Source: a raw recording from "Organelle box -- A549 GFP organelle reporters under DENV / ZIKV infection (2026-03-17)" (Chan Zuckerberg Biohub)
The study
Live A549 human lung adenocarcinoma cells, each well carrying one GFP-tagged organelle marker, were imaged in 3D every 6 h on a spinning-disk confocal: two uninfected replicate wells, one Dengue-infected and one Zika-infected.

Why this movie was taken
It is one of 18 uninfected control fields with this marker (wells A1 and B1; this one is B1), for comparison with infected fields. It was not chosen for what it shows. Left: GFP-tagged NPM1, a nucleolus marker, as a maximum projection that may not span the cells' whole depth, reduced in size and shown at gamma 0.7 with fixed contrast; the brightest parts can saturate. Right: label-free phase reconstructed from brightfield, one plane. Scale 0.353 µm per pixel. There are only five frames, at 0, 6, 12, 18 and 24 h after the first; cells can move, divide or detach unseen between them. No channel marks infection, predicted nucleus and membrane channels are not shown, and bleaching, drift and focus are uncorrected. Fields of one well may overlap and are not independent replicates.

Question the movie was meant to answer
Without virus, how do the NPM1 signal and the cells' number, shape and position compare across 24 h?

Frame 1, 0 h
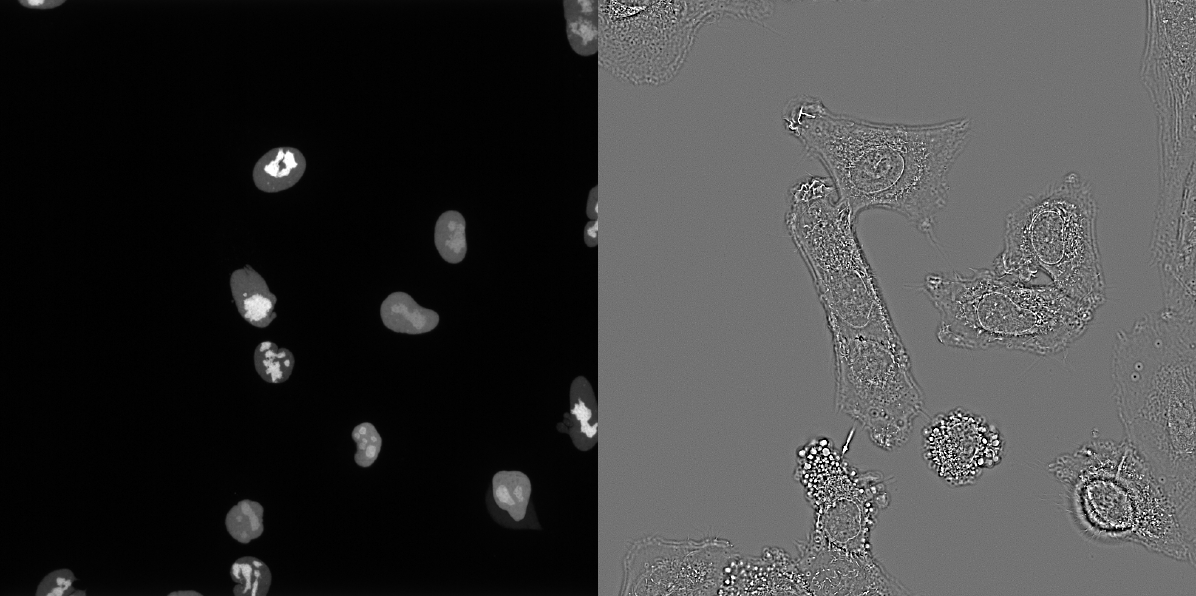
These A549 cells are building ribosomes in their nucleoli, condensates that form around active ribosomal RNA genes. NPM1 concentrates in the outer granular component, where it helps assemble ribosomal subunits, and it exchanges continually with a nucleoplasmic pool. Work in other cells shows that stress can shift NPM1 into the nucleoplasm [PMC5133708], and that mitosis disperses it. This uninfected well shows how much the marker and the cells vary without virus.

The population is sparse and in interphase, with about 15 labelled nuclei, several cut by the field edge, and no recognisable mitotic figure. NPM1 already partitions in two ways. Some nuclei hold intense, irregular, probably fused nucleoli, about five times brighter than their nucleoplasm; others, including the adjoining pair right of centre, have faint nucleoli less than twice as bright. One nucleus of the first kind carries about as much NPM1 in total as the dim pair, so amount alone does not explain the difference; cell-cycle stage, stress or separate subpopulations remain possible.

A few cells look less healthy. One isolated cell is rounded and packed with vesicles, with a small, indented nucleus, and a vesicle-rich cell lies nearby. A rounded cell at lower right has faint NPM1 in its cytoplasm although its nucleoli are intact, and two nuclei already carry small bumps or blebs. Stress, poor attachment or weak nuclear envelopes therefore occur here without added virus.

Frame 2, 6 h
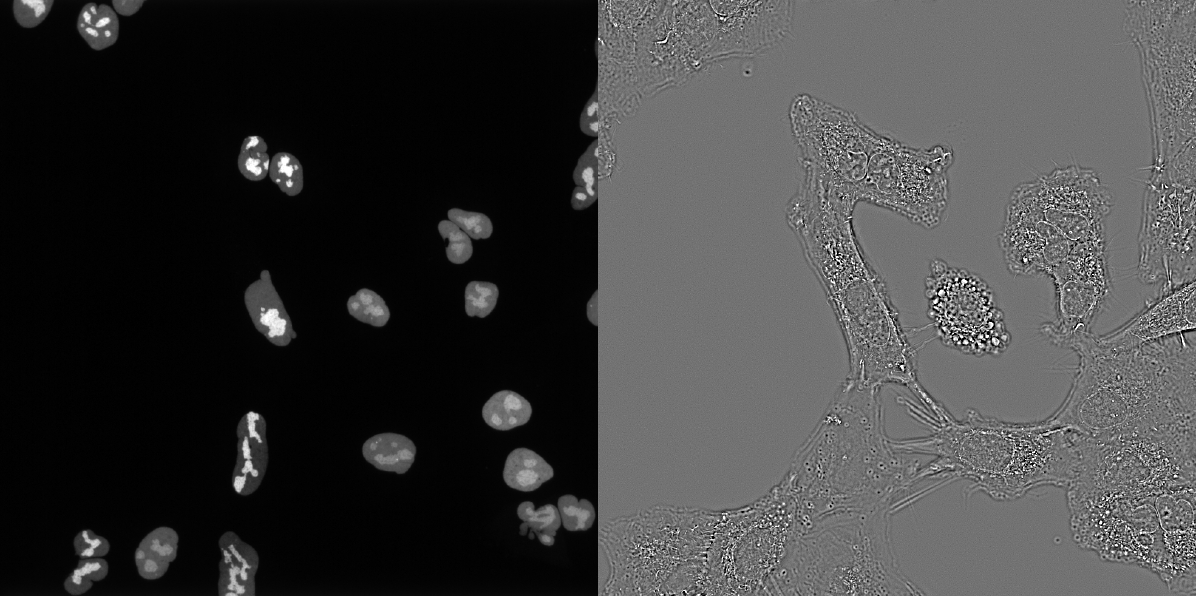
The uninfected population is growing and spreading: labelled nuclei rise from about 15 to about 23, probably through both division and migration from outside the field. Where one intensely labelled nucleus sat in the upper cell, two smaller ones now lie side by side, and the adjoining dim pair has become a cluster of three. Both probably reflect mitoses completed unseen. The two bright nuclei share one cell outline with no boundary visible between them, so cytokinesis may be unfinished or have failed. The new nuclei have nucleoli again, and each group keeps its pattern: nucleoli four or more times brighter than the nucleoplasm in one, about twice in the other. Because total NPM1 overlaps between the groups, this favours an inherited difference in how NPM1 partitions, not merely in its amount, over acute stress.

In the column below, the bumpy nucleus with one intense nucleolus has lengthened from about 23 to 27 µm and extended a small lobe. A nucleus about 32 µm long beneath it, with strung-out nucleoli, may be its former neighbour, stretched as that cell spread, but it holds about 60% more NPM1 and could be a newcomer.

The vesicle-packed cell has probably moved almost 50 µm and keeps its nucleoli, so it is unlikely to be dying, though still perhaps stressed. A lobed, fragmented nucleus at lower right, with a trace of NPM1 in the cytoplasm around it, suggests a faulty mitosis or nuclear blebbing with slight leakage.

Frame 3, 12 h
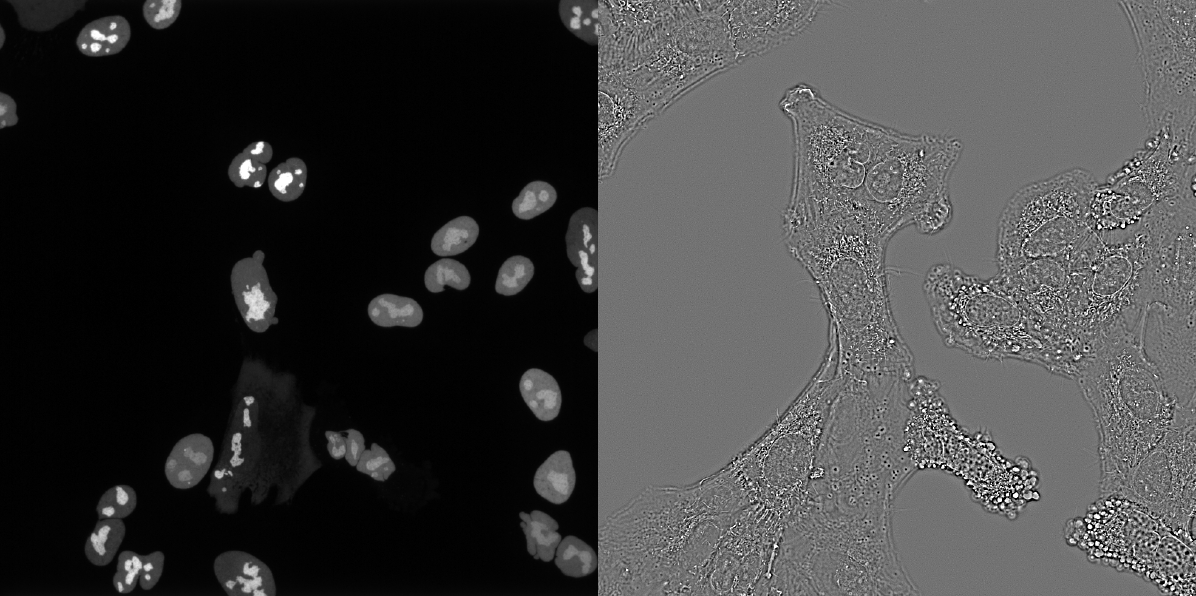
One cell in the central column has probably lost its nuclear barrier: NPM1 now faintly fills its flat cytoplasm to a ragged edge, around the same strung-out nucleoli. Its total NPM1 is close to what the intact nucleus held at 6 h, so existing protein has probably been redistributed. Mitotic breakdown is unlikely, since the nucleoli persist. Envelope rupture, letting the mobile nucleoplasmic pool escape while the condensed pool stays, fits better; in other cells cytoskeletal compression ruptures the interphase envelope [PMC8657813], and stretching may have done so here, though permeabilisation by dying is possible. A flat cell at the upper-left edge also has cytoplasmic NPM1, but its nucleus is not identifiable. The column nucleus above the leaking cell keeps small protrusions but contains its NPM1.

Next to the leaking cell, a flat cell with an oval nucleus has apparently been replaced by a contracted, vesicle-packed one with three joined nuclear lobes, each holding nucleoli. If it is the same cell, failed or multipolar mitosis is plausible, as is stress-driven nuclear deformation.

The vesicle-packed cell followed earlier has flattened and joined the neighbouring cluster, so that state can be reversible, weakening the persistent-stress reading. That cluster gained a similarly dim nucleus, by division or immigration. The paired bright nuclei still share one outline, which makes a binucleate cell more likely. Nuclear number rises only slightly.

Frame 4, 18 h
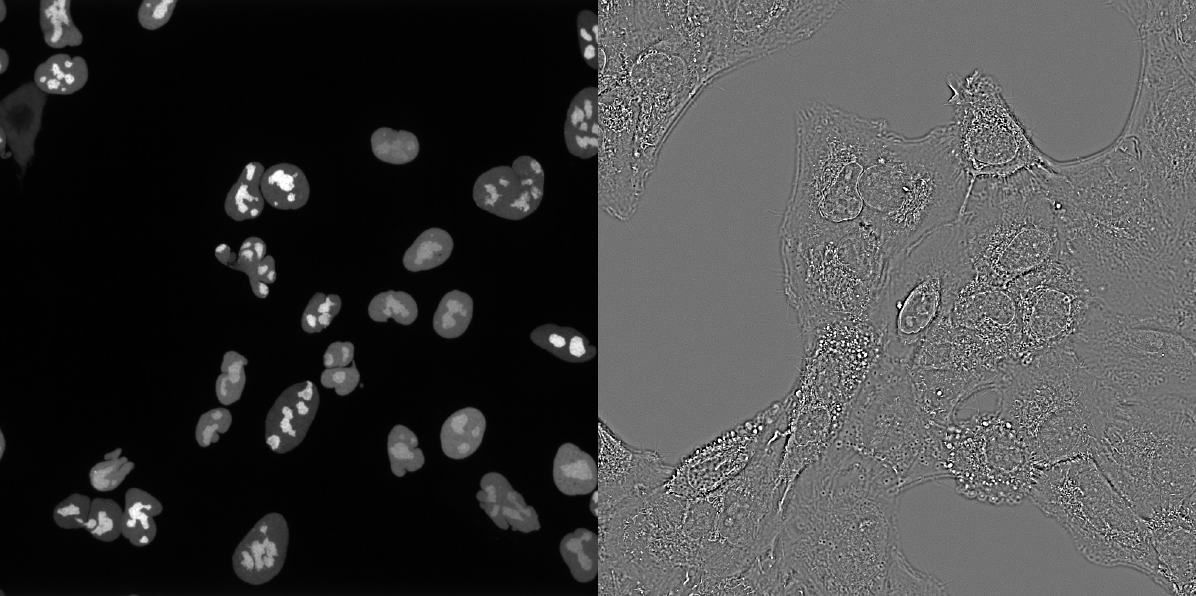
The cell that had leaked NPM1 has probably resealed its nuclear envelope. A large oval nucleus about 20 µm from its former position carries a similar string of nucleoli, now with NPM1 confined to its nucleoplasm and nearly the same total NPM1 as at 6 h. Repair plus reimport would explain this and weakens the dying-cell reading. Another cell, at the upper-left edge, shows diffuse cytoplasmic NPM1; its nucleus is mostly outside the field, so leakage is likely but less certain there.

Higher in that column, the nucleus with protrusions and one intense nucleolus has apparently given way to a multilobed nucleus with several nucleoli and a small satellite beside it. A compact nucleus of similar brightness lies nearby in a narrow, smooth-edged cell and could be its sister, since together they hold about as much NPM1 as the earlier nucleus. Missegregation in an unseen mitosis would fit, though interphase fragmentation remains possible. The earlier three-lobed nucleus may persist as a lobed nucleus about 15 µm away, in a vesicle-rich cell that has spread; the two-part nucleus, twice as far off, is a weaker match.

The paired bright nuclei still lie in one outline and have grown by about half in projected area since 6 h, as expected of interphase growth in a probably binucleate cell.

The column and right-hand cluster have met as cells spread and migrate into the gap. Distinct labelled nuclei rise from about 25 to 30, through division, immigration or both, and nearly all keep nucleoli.

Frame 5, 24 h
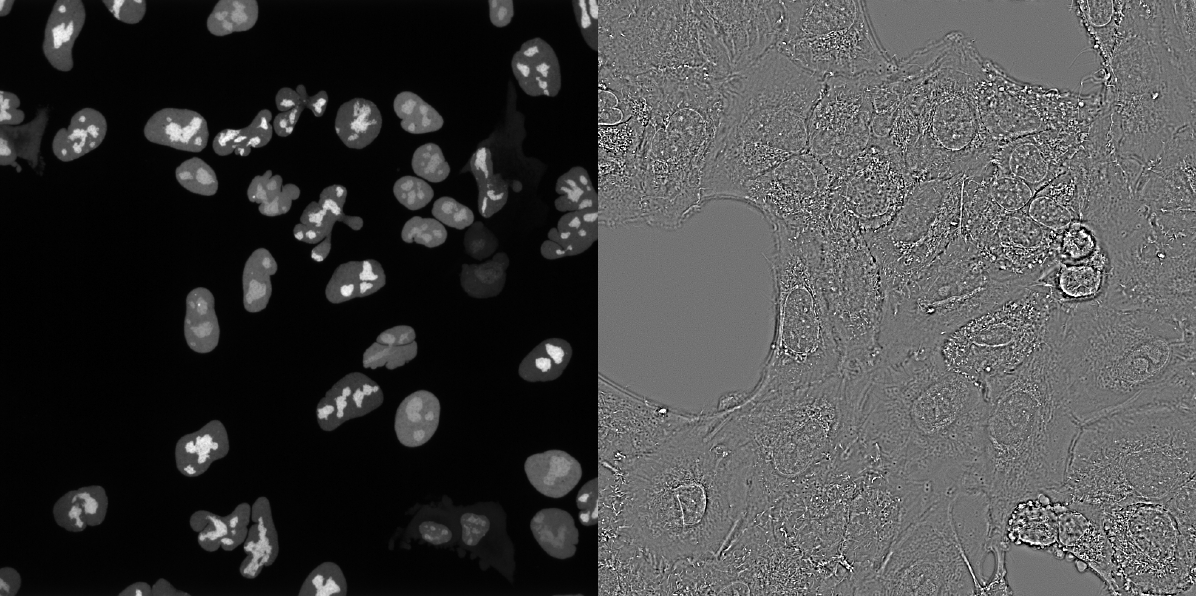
The uninfected cells are still proliferating and closing into a sheet, and the movie now shows its clearest candidate for a division just finishing. Two small, rounded cells touch right of centre, with dim, diffuse NPM1 and only faint internal patches, as expected when nucleoli are rebuilt just after mitosis; a similar pair occurs in another uninfected field, but rounding during death is possible. Above them, four small nuclei with weak nucleoli probably include recent daughters. Labelled nuclei rise from about 30 to about 45, too many for division alone at A549's roughly one-day cycle, so immigration must contribute, and the upper-left group has joined the sheet.

The string-nucleolus nucleus still confines its NPM1, supporting repair. A multilobed nucleus, possibly the earlier one, has stalked blebs, one lacking a nucleolus, and a second nucleus nearby has lobes joined by narrow bridges. Cytoplasmic NPM1 appears in about three further cells, all retaining nucleoli. In two, at the left edge and upper right, leakage fits. The third is a blebbing, vesicle-rich body with two similar nuclei holding many small nucleoli; recent mitosis, with nucleoli still coalescing and NPM1 still being imported, is as plausible there as rupture.

Across 24 h, nucleolar NPM1 persists in most cells, in the same two partition patterns as at 0 h, while misshapen nuclei and cytoplasmic NPM1 form part of the virus-free baseline.

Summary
NPM1 concentrates in nucleoli, where ribosomal subunits are assembled, and exchanges with a nucleoplasmic pool. In this uninfected well, most A549 cells kept that arrangement while a sparse population became a nearly continuous sheet. Labelled nuclei rose from about 15 at 0 h to 23, 25, 30 and about 45 at 24 h, through division and immigration. In every frame nuclei fell into two kinds, with nucleoli either about twice or more than three times as bright as the nucleoplasm, at overlapping total NPM1. By 6 h one bright nucleus had apparently become two, which still shared one cell outline at 18 h, so cytokinesis probably failed. At 24 h two small, rounded, touching cells with diffuse NPM1 were the best candidates for a recent division.

Some cells departed from this pattern. At 12 h one flat cell had NPM1 throughout its cytoplasm but retained nucleoli; a probable match at 18 and 24 h had nuclear NPM1 again, with similar total NPM1, suggesting repair of a ruptured envelope. Cytoplasmic NPM1 was seen in other cells too, including one rounded cell at 0 h. Nuclear bumps and blebs were present from 0 h, with strongly lobed nuclei from 6 h, and a vesicle-packed cell seen at 0 and 6 h had probably spread by 12 h.

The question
Partly. Without virus, NPM1 stayed mainly nucleolar or nuclear in most cells in every frame, although intensity, nucleolar shape and the nucleoplasmic share varied between cells. Labelled nuclei roughly tripled between 0 and 24 h, and cells spread, migrated and joined into a sheet, most clearly at 18 and 24 h. Strongly misshapen nuclei became more evident, and cytoplasmic NPM1 was clear in one to three cells at 0, 12, 18 and 24 h and only a trace at 6 h. Six-hour gaps leave divisions, deaths and identities uncertain, and saturation, projection and uncorrected focus or bleaching limit intensity comparisons. One field cannot represent the well, and nothing here shows what infection would change.

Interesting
1. One cell apparently lost and then regained nuclear confinement of NPM1 while retaining nucleoli. Its total NPM1 was about the same before, during and after, as envelope rupture and repair would predict. The cytoplasmic NPM1 is clear at 12 h; recovery is moderately certain because it depends on matching cells. Imaging every few minutes with an NLS reporter and a rupture marker such as cGAS or BAF would test it.

2. NPM1 partitions in two distinct ways in neighbouring cells, unrelated to its total amount and apparently kept through division. Genetic or clonal differences in the tagged protein, or in nucleolar state, could explain this. I am confident of the two classes but not of the cause. Subcloning each kind, sequencing the tag and staining endogenous NPM1 would test it.

3. Multilobed nuclei, stalked blebs, a small satellite and a probable binucleate cell occur without virus. Faulty mitosis, mechanical deformation or effects of tagging could explain them. I am confident of the shapes but unsure of the cause. Continuous imaging of histone and lamin markers, with untagged A549 controls, would separate these possibilities.

